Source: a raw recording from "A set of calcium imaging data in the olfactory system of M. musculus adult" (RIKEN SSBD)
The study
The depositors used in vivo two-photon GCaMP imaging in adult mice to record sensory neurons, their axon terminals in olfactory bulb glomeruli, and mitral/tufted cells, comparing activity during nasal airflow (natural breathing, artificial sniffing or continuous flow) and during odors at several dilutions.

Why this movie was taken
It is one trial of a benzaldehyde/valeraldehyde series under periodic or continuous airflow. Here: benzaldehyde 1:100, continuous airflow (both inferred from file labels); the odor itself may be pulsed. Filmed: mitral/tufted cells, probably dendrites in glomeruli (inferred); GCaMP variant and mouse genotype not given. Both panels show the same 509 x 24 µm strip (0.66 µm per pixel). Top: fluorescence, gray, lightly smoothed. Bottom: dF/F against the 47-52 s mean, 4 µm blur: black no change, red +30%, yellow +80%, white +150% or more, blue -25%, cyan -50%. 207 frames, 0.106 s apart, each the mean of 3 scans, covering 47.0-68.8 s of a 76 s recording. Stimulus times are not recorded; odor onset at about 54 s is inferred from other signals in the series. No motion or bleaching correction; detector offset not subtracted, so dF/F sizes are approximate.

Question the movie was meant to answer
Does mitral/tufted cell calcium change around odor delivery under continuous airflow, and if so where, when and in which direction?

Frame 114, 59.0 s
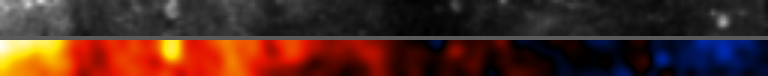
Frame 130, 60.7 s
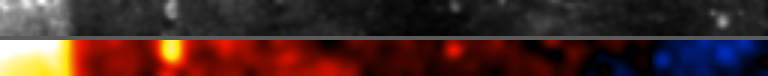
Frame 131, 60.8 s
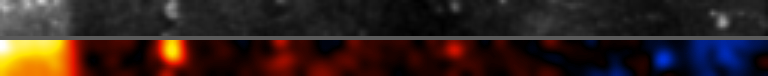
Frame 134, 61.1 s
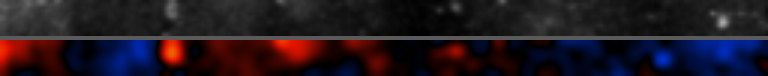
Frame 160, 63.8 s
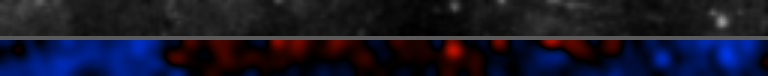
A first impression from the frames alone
Post-odor undershoot does not follow the size of the preceding excitation. Seen: from about 61.9 to 63.7 s the end glomerulus and adjoining zone sink together by a similar amount (about 5-14%). The border between them, which is sharp during odor, almost disappears in the dF/F. The undershoot ends abruptly at the thick process. The third zone burst as strongly as the adjoining zone in the last cycles (about 100-111%) but shows no undershoot and stays slightly raised. Zones with very different peaks (>150% and about 110%) therefore share an after-effect, while two zones with matched late peaks have opposite ones. Inference: an afterhyperpolarization set only by each tuft's own calcium load would not predict this. A shared inhibitory domain, or withdrawal of a resting input common to the end and adjoining glomeruli, fits better. The domains of excitation and after-suppression may be different maps. Caveat: zones with different resting firing have different room to fall.

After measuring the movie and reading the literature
Post-odor calcium dip does not track burst size
In two of two matched trials, two neighbouring zones of one mouse's smell-circuit strip fall below resting calcium after benzaldehyde while a third zone, which had just burst about as strongly, does not, so burst size alone does not set the dip, though what does is untested.

The cause is untested: only mitral/tufted calcium was recorded, in one strip, and axial drift cannot be checked. What follows separates what was seen from what is inferred.

Seen. After benzaldehyde stops under continuous airflow, the end zone and its neighbour sink below rest and the zone beyond the thick process does not, in 2 of 2 trials: -8.4, -12.3, +5.9% in this movie, and -9.2, -10.9, +8.3% in the repeat. Pre-odor blocks wander by at most about 3% in the end zone and 1% in the others. The step is at the process. Correcting a lateral drift of about 1 um, or varying the detector offset, keeps it, and averaging or smoothing would not create it.

The claim that burst size alone does not set the dip survives. Adjoining and third zones have matching late bursts (peaks 113 and 114%) but part afterwards. Valeraldehyde drives the adjoining zone harder (92 and 78% against 57-61%) yet the dip is smaller (-1.0 and -6.0%) in 2 of 2 trials, at 12 of 12 positions in each comparison. Only one of those trials has the same airflow.

Several results pull the other way. Along the left part of the strip, bigger bursts do go with deeper dips (rho about -0.6). Measured against a neighbouring zone, the odor difference is halved. The third zone rises after valeraldehyde too, though hardly excited, so its rise may hide a dip. Two right-hand zones dip with almost no burst and do not recover. Within the adjoining zone the dip follows resting fluorescence closely (r -0.95), although the third zone has the same resting level and no dip. Under periodic benzaldehyde the dip lasts about one cycle before sniff-locked activity returns.

The shared inhibitory domain is weaker. After valeraldehyde/periodic the adjoining zone dips while the end zone does not, and the end zone recovers sooner. Their fast fluctuations are uncorrelated, but that test has limited power. The process is also an excitation border, since valeraldehyde excites one side only, so separate excitation and suppression maps are not required. An odor-specific domain is not excluded.

I favour, at about 55%, zone-specific states set by odor and airflow. The nearest paper I opened (PMC13066794) already shows excited mouse glomeruli suppressed after offset. The matched-neighbour and two-odor comparisons are what I did not find; the source paper was unavailable. A modest new case.

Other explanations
1. Shared inhibitory domain or common resting input for end and adjoining (the first reader's choice). For: similar depth and nearly lost border in 2 of 2 benzaldehyde/continuous trials. Against: adjoining dips alone after valeraldehyde/periodic (-6.0 vs +0.4%, 1 trial); end recovers sooner in 2 of 2; fast fluctuations uncorrelated (r 0.05-0.13). That null is weak: halves of the adjoining zone correlate only 0.28-0.48 with each other. The end zone was hardly excited by valeraldehyde, so an odor-specific domain is still open. About 20%.

2. After-hyperpolarization scaled to own calcium load. For: position-wise rho about -0.6. Against: matched zones with opposite outcome; bigger burst with smaller dip in one zone. Alone about 7%; as a contributor likely.

3. Room to fall. For: within the adjoining zone the dip follows resting fluorescence (r -0.95 in 2 of 2; partial -0.88, whereas burst loses its negative relation, partial +0.5). Against: third has equal resting fluorescence (0.172 vs 0.171) and no dip. Alone about 10%.

4. Motion, focus or processing: lateral shift and offset do not explain it; axial drift untested. About 8%.

5. A slow positive signal masking dips: third and 4th zones rise about 7% after valeraldehyde/continuous though hardly excited. Taken relative to the 4th zone, adjoining is -13.5 and -15.8 after benzaldehyde but also -6.4 and -8.6 after valeraldehyde. So the odor difference shrinks to about half but keeps its direction. The third zone's rise may hide a dip.

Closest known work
Nearest: PMC13066794 (opened). Mouse mitral/tufted glomerular dendrites by two-photon imaging, 5 s odors, awake. Same: glomeruli excited during odor are suppressed after it, others turn on, for seconds; release of odor-evoked inhibition and intrinsic adaptation are discussed. Differs: it reports anticorrelation across glomeruli; in the passages read it does not compare neighbours matched for excitation, or one glomerulus across odors, for dip against burst. Left as new: only those two comparisons, in one strip.

PMC8059884 (opened): glutamate imaging; suppressive mitral/tufted calcium responses often come with reduced glutamate. A plausible cause; post-odor dips against burst size not tested in the passages read.

PMC4463813 (opened): mitral AHP grows with firing frequency, is mainly potassium with recurrent synaptic parts; concerns spike timing in milliseconds.

PMC3578271 (opened): juxtaglomerular cells with offset and inhibited responses.

PMC4219419, PMC5719977, PMC6397952, PMC4585128: not opened, abstracts only (heterogeneous responses, adaptation, concentration change, habituation).

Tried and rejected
Lateral motion: shift search and synthetic shifts, not the cause (a check failed on a software error). Offset: sign and ordering kept for 0-0.09. Bleaching: pre-odor blocks flat and dips largely recover; not so for the right-hand zones. Burst size as sole cause: rejected by the zone and odor comparisons, but a position-wise relation exists. Resting fluorescence: holds within the adjoining zone, fails between zones. Across all zones in continuous trials, burst and after-change correlate -0.39, p 0.06, n=24 zone-trials, not independent. Shared fast input: none seen, weak test. The baseline block ranges printed in a check included odor frames and were replaced in a check. Fitted constant differs for movie 93 (0.120 vs 0.094); the dF/F panel, which does not use it, gives -0.9%.

Processing: each frame averages 3 scans and panels are smoothed; this can widen the step or dilute the dip but would not make a negative change between two positive zones. dF/F division can change sizes, not signs. The excerpt ends at 68.8 of 76 s, so full recovery is not seen.

